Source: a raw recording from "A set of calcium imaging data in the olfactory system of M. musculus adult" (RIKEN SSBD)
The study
The collection holds in vivo two-photon GCaMP recordings from the adult mouse olfactory system (sensory neuron cell bodies, their axon terminals in olfactory bulb glomeruli, and mitral/tufted cells), comparing activity during nasal airflow and during odors.

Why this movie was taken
It is one of several repeat trials at airflow rates 100, 200 and 300 (probably mL/min) in the same field, posterior1; this is rate 300, trial 4. It shows olfactory sensory neuron axon terminals in glomeruli of a living mouse; the GCaMP variant is not recorded. Both panels show the same 509 x 509 µm field, 1.99 µm per pixel. Left: fluorescence (gray, fixed contrast, lightly smoothed). Right: dF/F against the mean of 0-9 s, after 4 µm blur: black no change, red +12%, yellow +32%, white +60% or more, blue -10%, cyan -20%. 104 frames, 0.429 s apart, 3-frame running mean, 0.0 to 44.2 s. Stimulus times are not recorded; onset near 13 s is only inferred from other trials, and offset is unknown. There is no motion or bleaching correction; sniffs are not resolved, and fast flicker or banding may be aliasing. The recording was not chosen for its content and may be uneventful.

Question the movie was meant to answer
Does the calcium signal in sensory axon terminals change during nasal airflow, and if so when and in which glomeruli?

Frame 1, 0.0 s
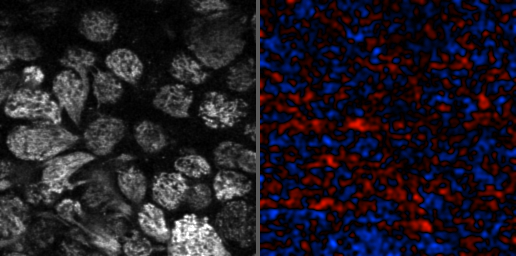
Each rounded glomerulus gathers axon terminals of olfactory sensory neurons that, as known from other work, mostly share one odorant receptor. Here the terminals form a bright mesh, and its dark gaps are probably occupied by unlabelled dendrites of mitral, tufted and periglomerular cells. Streaming fibres and tapered glomerular ends show axon bundles leaving the nerve layer and fanning out into their targets. Spikes arriving from the nose open presynaptic calcium channels; calcium drives glutamate release and raises GCaMP fluorescence, while local interneurons can restrain that entry through GABA-B and D2 receptors.

The experiment asks whether air movement itself recruits this input. In earlier work many sensory neurons responded to mechanical pressure as well as odor, apparently through the same cAMP cascade, so airflow might activate some glomeruli more than others.

For now the terminals appear to be at baseline. Unequal resting brightness between glomeruli could reflect GCaMP expression, depth or resting calcium, so it does not rank their activity. Weak dF/F changes are patchy and ignore glomerular borders; their bands follow scan lines, suggesting movement or sniff-linked fluctuation sampled line by line rather than sustained activation of any particular glomerulus.

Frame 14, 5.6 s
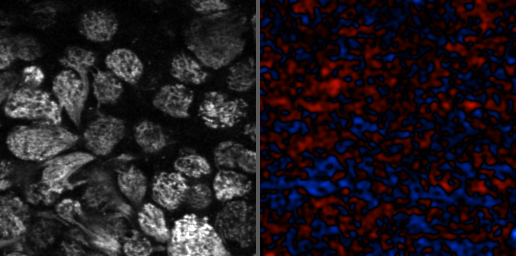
The sensory terminals stay at rest through these first 5.6 s: no glomerulus rises or falls as a unit and holds the change. The mesh of axon terminals keeps its brightness and position, so the tissue is steady enough for a later calcium rise to be recognised. dF/F wanders by about 10% or less and reverses sign within a second or two. The weak rise now spread over the upper-left glomeruli also crosses the dark spaces between them, which is not what input from a single receptor type would look like.

Rest need not mean silence. In other work, olfactory sensory neurons fire spontaneously at low rates. Thousands of their axons converge on each glomerulus, so unsynchronised spikes would probably average into a steady resting calcium level. Breathing could add a shared rhythm, but sampling this slow cannot separate it from small tissue movements. Because this period lies within the 0-9 s reference, near-zero average change is partly built in.

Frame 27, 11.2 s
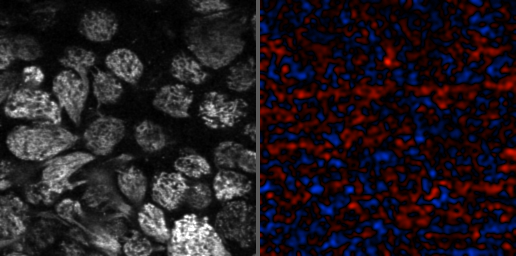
The sensory terminals remain at rest, with no glomerulus rising or falling as a unit and holding the change. This is now a firmer result, because the last two seconds fall outside the 0-9 s reference and the terminals still sit near their earlier level. Steady fluorescence means that calcium entering with spontaneous spikes is probably matched by pumps and exchangers removing it. Tonic GABA-B inhibition, reported at these terminals in other work, may help keep that entry low.

The closest thing to a glomerular signal is a weak rise over part of one glomerulus near the right edge at 9.4-10.3 s. It reaches about 7% in that patch but only 1-2% across the whole glomerulus, within the noise. By 11.2 s it has dissolved into streaks that also cross neighbouring tissue, so it does not count as a response. If airflow begins near 13 s as inferred, this is the last quiet stretch, and a real response should fill whole glomeruli and outlast these fluctuations.

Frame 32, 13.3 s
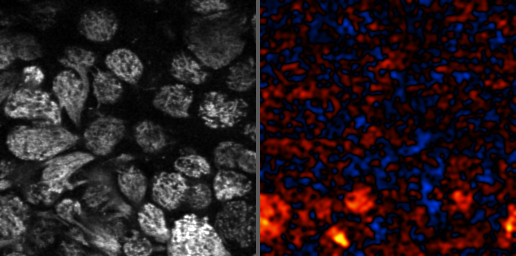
Sensory axons feeding a few glomeruli have begun to fire together, and calcium is entering their terminals. The terminals were still at baseline at 12.9 s; by 13.3 s GCaMP has risen about 15-40% in compact patches. These patches match the glomerulus at the lower-left edge, dim ones among the streaming fibres and beside the bright mesh on the right, and part of one at the lower-right edge. They have glomerular outlines, unlike the earlier streaks. Near-simultaneous onset in separated glomeruli suggests shared drive from the nose rather than spread within the bulb.

The timing fits the inferred airflow onset, though trace odor in the air could recruit the same receptors. The large bright glomerulus among them barely changes, suggesting selective input, although high resting fluorescence can shrink dF/F. The quiet upper glomeruli cannot yet be called unresponsive: onset may have come partway through a scan, after their lines were recorded. Frame averaging also blurs exact onset and size.

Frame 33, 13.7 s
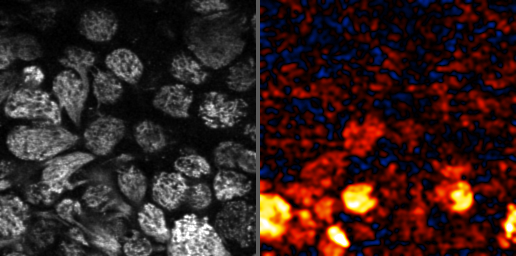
The sensory axons are driving the same glomeruli harder, and more glomeruli are joining in. The terminals at the lower-left edge, among the streaming fibres, beside the bright mesh and at the lower-right edge have gone from about 15-40% to roughly 35-60% in sharply bounded patches. Calcium entry is probably outpacing clearance as spikes from many converging axons add up, although frame averaging stretches an abrupt onset into this ramp.

Weaker rises of about 5-10% now fill the round central glomerulus and the elongated bright one below it, with about 20% in a small one near the fibres. Graded strength fits receptor types differing in sensitivity to the stimulus, be it pressure or trace odor, but dim resting terminals also exaggerate dF/F. The large bright glomerulus still barely changes.

The upper glomeruli have now been scanned again after onset without rising as units, so scan timing alone no longer explains their quiet; they are slower, weakly driven or unresponsive.

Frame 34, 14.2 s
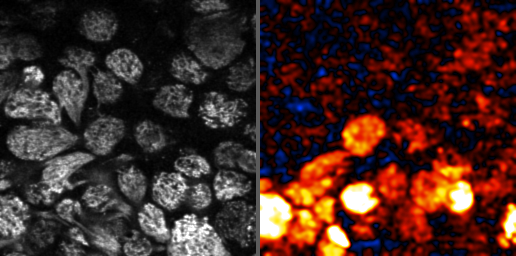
The sensory input is still strengthening and reaching more glomeruli. Terminals in the strongest ones, at the lower-left edge, among the fibres, beside the bright mesh and at the lower-right edge, have passed the 60% top of the dF/F map; their raw GCaMP brightness puts them at about 65-95% above rest. The round central glomerulus and the elongated bright one below it have climbed from about 5-10% to 15-20%. The bright mesh and the glomerulus just above it have reached similar levels, while the tapered oval glomerulus between centre and mesh and the small one right of the central one are just emerging at about 10-13%.

Later recruitment need not mean later spikes: weakly driven terminals probably take longer to accumulate calcium above the noise, and frame averaging adds to the delay.

The large oval glomerulus beside the active central one stays flat, as does the large bright one. Such sharp contrasts between neighbours argue against tissue movement or spreading calcium and favour receptor-specific input. The large upper-right glomerulus shows only a faint, poorly bounded rise, not yet a response.

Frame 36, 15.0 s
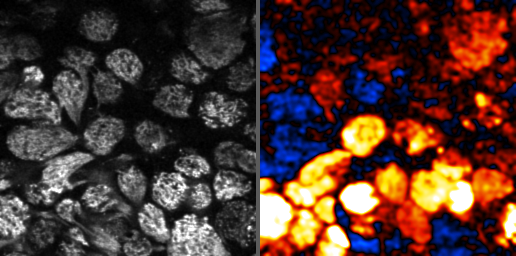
Sensory input is now pushing glomeruli in opposite directions: active terminals keep loading calcium while a separate set begins to fall below rest. Since 14.2 s the round central and elongated bright glomeruli have risen from about 15-20% to 30-35%, more in their brightest parts. The large upper-right glomerulus now fills its outline at about 15%, so its earlier faint rise was an emerging response. An upper-left teardrop glomerulus joins weakly, and the bright glomerulus beside the large bright one reaches about 15%.

Meanwhile GCaMP drops by about 9% in a glomerulus at the upper-left edge, 7% at the bright end of the fibre bundle and 4-6% in the meshwork above the large oval and a small neighbour of the teardrop. The large oval and large bright glomeruli have only begun to fall, by about 3%. Their glomerular outlines, beside rising neighbours, argue against a general focus shift. Tonic firing may have fallen, as when odors inhibit some fly sensory neurons (PMC5676773). Local interneurons could instead reduce calcium entry: GABA-B inhibition here is reported to act mostly within a glomerulus (PMC7335155), a poor fit where no rise came first, whereas dopamine from short axon cells, which span many glomeruli (PMC7304284), could act through D2 receptors. Local blood-volume changes could also contribute.

One right-hand glomerulus brightens only in spots, perhaps from a responsive subset of its axons or from axons passing through.

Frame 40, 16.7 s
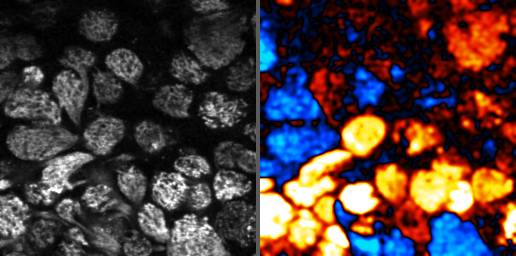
The sensory input is passing its peak, with excitation levelling off while suppression deepens and spreads. The strongest glomeruli, at the lower-left edge, among the fibres, beside the bright mesh and at the lower-right edge, peak at about 90-120% around 15.0-15.9 s and have already slipped by a few to about 20 percentage points. The central glomerulus gains little after 15.4 s and holds near 40%, so calcium entry there is probably nearing balance with clearance. The elongated bright glomerulus still creeps up to just under 40%, and the right-hand one rises from about 20% to 30%. The bright glomerulus beside the large bright one halves from its brief 15% rise, perhaps through adaptation or local inhibition.

The large oval glomerulus, the meshwork above it and the large bright glomerulus fall smoothly from about 3-6% to about 13% below rest, the upper-left edge one and the end of the fibre bundle reach about 20%, and the small bright glomerulus above the meshwork joins them from 15.9 s. Such a slow, steady fall fits tonic calcium entry being cut while residual calcium and GCaMP signal decay. Its confinement within glomerular outlines argues against bleaching or a general focus shift. It cannot separate reduced firing in the nose from inhibition at the terminals.

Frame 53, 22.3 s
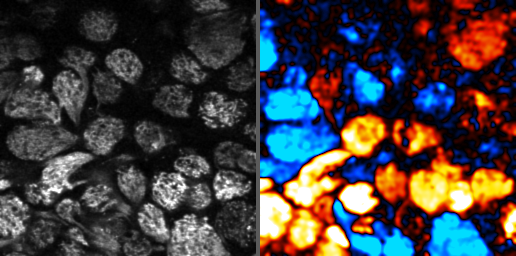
Sensory input persists, but most excited glomeruli are now adapting while suppression settles at a lower level. The strongest sag too, although they stay above the top of the dF/F map: the one among the fibres goes from about 115% to 90% and the one beside the bright mesh from about 80% to 60%. The central glomerulus sags from about 40% to 34%, mostly in its core, so the balance suggested earlier did not last. The tapered oval glomerulus drops from about 32% to 21%, and the small one near the fibres fades from about 40% to 16%. The large upper-right glomerulus barely sags and the right-hand one holds near 30%.

Uneven decline argues against uniform bleaching or simple loss of airflow. Calcium-calmodulin feedback on the cilia's cAMP-gated channels, a known cause of adaptation (PMC7198493), probably desensitises some sensory neurons, or presynaptic inhibition trims calcium entry.

The large oval and large bright glomeruli reach about 20% below rest, the meshwork about 23%, and the upper-left edge glomerulus and the end of the fibre bundle nearly 30%. The teardrop's neighbour slows near 16-19% below rest, and a glomerulus above and right of the central one newly falls about 10%. This near-plateau suggests that tonic calcium entry stays low, whether through reduced firing or sustained inhibition.

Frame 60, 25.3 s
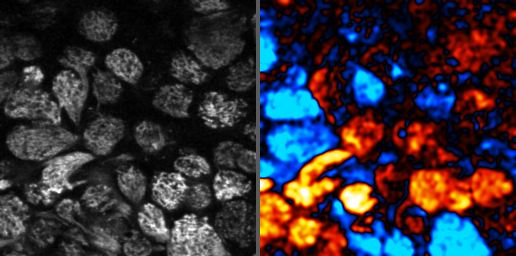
The shared drive from the nose appears to be ending. Excited glomeruli barely change until about 23.2 s, then nearly all decline together from 23.6-24.0 s. The central glomerulus falls from about 32% to 12%, the tapered oval from about 18% to 4%, and the lower-right one from about 65% to 6%. Even the strongest, among the fibres, drops from about 90% to 50%. This synchrony fits airflow stopping near 23.5-24 s better than the uneven adaptation seen before, though offset is not recorded. As spiking slows, pumps and exchangers probably clear terminal calcium, with GCaMP unbinding and frame averaging stretching the fall. Different decay rates may reflect lingering receptor-cell firing or calcium load.

The meshwork and the large bright glomerulus stay 20-23% below rest, and the large oval eases only slightly, to about 16%. Suppression therefore does not simply mirror neighbouring excitation moment by moment; tonic firing may recover slowly, or presynaptic inhibition may outlast the input.

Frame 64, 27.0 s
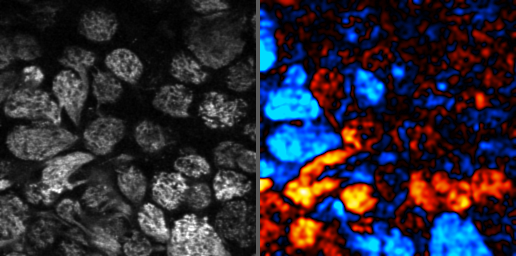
Sensory input keeps draining away, and suppression is now starting to lift as well. Terminal calcium continues down in nearly every excited glomerulus: the strongest, among the fibres, falls from about 50% to 28%, the large upper-right one nearly reaches baseline, and the small one right of the centre fades to scattered spots. This continuing fall supports the end of a shared drive, with leftover differences probably reflecting calcium load or lingering spikes. The central glomerulus empties in its core first, leaving a lopsided rim near 24%. That rim had risen to about 60% during the drive, against about 35% in the core, so a more strongly driven group of axons probably ends there, or a neighbouring glomerulus overlaps it in depth.

Among suppressed glomeruli, the one above and right of the centre approaches baseline, the large bright one and the end of the fibre bundle recover to about 15-17% below rest, and the meshwork eases from about 23% to 20%; the large oval waits near 16%. Recovery trailing the fall in excitation fits slow return of tonic firing or fading presynaptic inhibition. That reversal also argues against bleaching as the main cause, at least where recovery is clear.

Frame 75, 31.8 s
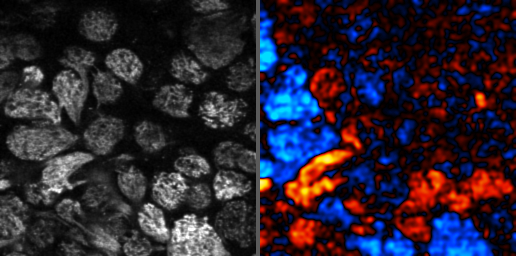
Input is still shutting down, but glomeruli are now returning toward rest on clearly different timescales. Terminal calcium in the glomerulus among the fibres, once the strongest, falls from about 28% to 4%, mostly by 30 s. The bright mesh and its right-hand neighbours, by contrast, stay near 10-13%, so the size of the earlier response does not alone set decay time. Some sensory axons probably keep firing after the drive ends, or clear calcium more slowly. The elongated bright glomerulus also holds about 27% in two bands near its edges, while its core is back at baseline. The bands are where its terminals had risen most, to about 60% during the drive, and sideways tissue movement of half a micrometre or less could add only about 3%; lingering input to some of its axons is therefore more likely, though a small focus change is not excluded.

Suppression lifts gradually: the large oval and the large bright glomerulus reach about 10% below rest, the teardrop's neighbour about 6%, and the meshwork about 16%. This supports slow recovery of tonic calcium entry, though not where it was reduced. The teardrop and the bright glomerulus beside the large bright one sit near 5% above rest, too little to separate a weak rebound from drift.

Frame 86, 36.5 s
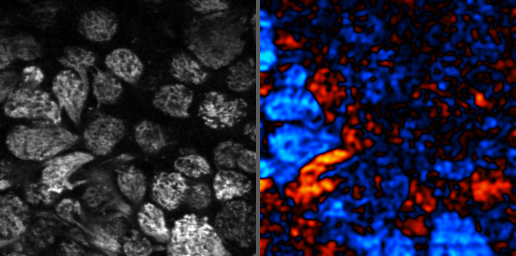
Residual excitation is draining from the late-decaying glomeruli, while recovery from suppression has nearly stalled. Terminal calcium in the bright mesh and its dim right-hand neighbour falls from about 11% to 2-3%. The next glomerulus to the right stays near 10-12% throughout. Its axons probably keep firing longer or clear calcium more slowly.

The tapered oval glomerulus and the one just above the mesh, both excited earlier, settle about 4-5% below rest. Spike-driven after-hyperpolarisation, desensitised cilia or lingering GABA-B inhibition could cut tonic firing or calcium entry. However, glomeruli that never responded also fall by 2-3% at 36.5 s, so much of this undershoot may be drift.

The meshwork eases slightly to about 14% below rest, but the large oval and large bright glomeruli stay roughly 10-12% below. The elongated bright glomerulus keeps its two bands near 25%, in the parts most strongly driven earlier, so persistent input remains more plausible there than sideways displacement.

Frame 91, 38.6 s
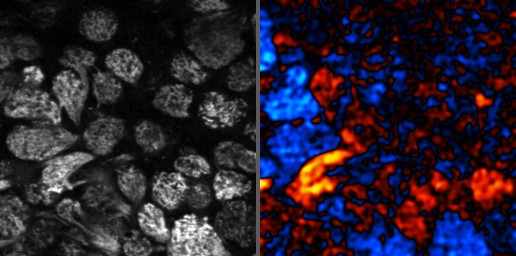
Most sensory terminals drift upward together by a few percent, so this looks like a shared slow shift rather than a second volley of input. The large oval and large bright glomeruli ease from about 11-12% to 7% below rest, and the tapered oval loses its small undershoot by 38.6 s; the meshwork above the large oval stays near 12-13% below. A modest return of tonic firing or easing presynaptic inhibition could raise terminal calcium this way, but so could slow tissue drift or a breathing-linked fluctuation. The reversal argues against bleaching as the cause of the undershoot.

The right-hand glomerulus next to the dim one stays up at about 12-13%, where lingering sensory firing remains possible. The elongated bright glomerulus strengthens in the same edge bands, from about 23% to 30%, more than the shared drift, so its input may have picked up slightly.

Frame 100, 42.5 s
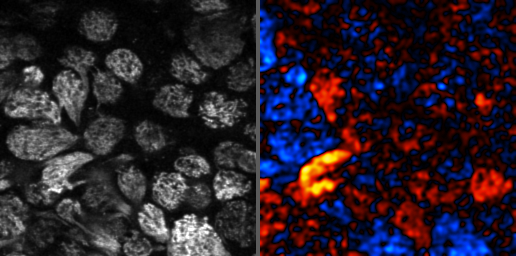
The sensory terminals are still creeping toward rest about 19 s after the drive apparently ended, and the slowest of the main suppressed glomeruli is catching up. The meshwork above the large oval eases from about 12% to 5% below rest, partly after 42 s, while the oval and the large bright glomerulus stay near 5-6% below. The upper-left edge glomerulus, the most deeply suppressed, is still about 11% down. Tonic calcium entry is probably returning slowly, though reduced firing and presynaptic inhibition remain indistinguishable.

Terminals in the bright mesh drop from about 9% at 40.3 s to 4%. The right-hand glomerulus peaks near 14% at 41.2 s and then eases to about 10%, so any lingering firing there is also fading.

The elongated bright glomerulus stays near 30% in the same two bands. Calcium draining after a past volley should fall, so sensory axons in part of the glomerulus may remain active; a slow focus change is the main alternative. The teardrop rises from about 6% to 10%, consistent with weak rebound or drift.

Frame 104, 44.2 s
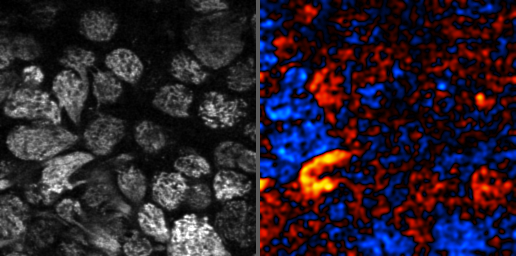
The sensory terminals end the recording close to rest but not fully recovered. The meshwork, the large oval and the large bright glomerulus sit about 6-7% below rest, a 1-2% dip since 42.5 s that is no larger than the resting fluctuations. Some 20 s after the apparent end of the drive, tonic calcium entry may still be reduced there, but a residue this small could also be drift or slight bleaching.

The right-hand glomerulus has declined to about 7-8%. The elongated one keeps its edge bands near 30% around a dim core. Prolonged firing in some of its axons is the likelier reading, since the tissue has moved sideways by less than half a micrometre; a focus change remains possible.

Overall, the terminals did change: selected glomeruli were excited from about 13 s, others were suppressed from about 15 s, and excitation collapsed together from about 24 s. Airflow is the likely trigger, though without stimulus times or a no-flow trial this movie cannot exclude trace odor.

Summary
Olfactory sensory axons, mostly sorted by receptor type as known from other work, end in glomeruli. Spikes from the nose there admit calcium, which GCaMP reports and which drives transmitter release. Until 12.9 s the terminals stayed at rest. At 13.3 s several separated glomeruli rose together; the strongest peaked at about 90-120% near 15 s while weaker ones were joining, so axons of several receptor types had probably been recruited. From about 15 s other glomeruli, including the large oval and large bright ones, fell below rest, reaching about 20% by 22.3 s and nearly 30% in one at the upper-left edge. Reduced firing in the nose or presynaptic inhibition could explain this. Most excited glomeruli, including the strongest, meanwhile sagged, suggesting adaptation. From about 24 s excitation declined nearly everywhere, as if the shared drive had ended, and suppression lifted later and more slowly. At 44.2 s most terminals were near rest, but several suppressed glomeruli stayed about 6-7% low, a right-hand one stayed about 8% up, and an elongated one kept bands near 30%.

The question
Largely answered. Terminal calcium clearly changes: selected glomeruli rise from 13.3 s (strong by 13.7 s), others fall from about 15 s, and both patterns coexist at 22.3 s. The strongest increases are in the glomeruli at the lower-left edge, among the fibres, beside the bright mesh and at the lower-right edge; the round central, elongated bright and tapered oval ones rise more moderately. The large oval, the meshwork above it, the large bright glomerulus and the upper-left edge one decrease. Several upper glomeruli never respond clearly. Excitation collapses from about 24 s. Two other trials at rate 300 repeat nearly the same map and timing, and single trials at 200 and 100 give weaker responses: about 20 s the glomerulus among the fibres stands near 100%, 85% and 30% above rest, and the meshwork about 20%, 15% and 5% below. This grading supports airflow as the driver, and deodorized airflow alone is known to entrain bulb activity in rats (PMC3027679). Faster flow would also deliver more trace odor, so that remains possible without stimulus times or a no-flow trial.

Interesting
1. The suppression is repeatable, and some of the brightest resting glomeruli fell while the dim one among the fibres rose strongly. Terminals with high tonic calcium may have more to lose. That link is weak, because fairly dim glomeruli also fell, some bright ones did not, and GCaMP expression and dF/F scaling confound it. GABA-B inhibition of these terminals is thought to act mostly within a glomerulus (PMC7335155), so it fits poorly where no rise came first; reduced firing or dopamine from short axon cells fits better. Blocking GABA-B and D2 receptors, and recording the cell bodies in the nose, would separate these; a calcium-insensitive fluorophore would check for blood-volume effects.

2. Decay did not follow response size: the glomerulus among the fibres, near 90% before the drive ended, emptied mostly by 30 s, whereas the right-hand one, near 30%, still held 10-15% at about 41 s. Prolonged firing or slow clearance could explain this, with moderate confidence. Brief nerve stimulation would distinguish them.

3. The elongated glomerulus kept edge bands near 30% around a dim core at 44.2 s. The bands match its most strongly driven parts, recur in two other trials at rate 300, and far exceed what the measured sideways movement could produce. Lasting activity in some of its axons, or two glomeruli overlapping in depth, is likely, with moderate confidence; a repeatable focus change is not excluded. Volume imaging with a reference dye would decide.

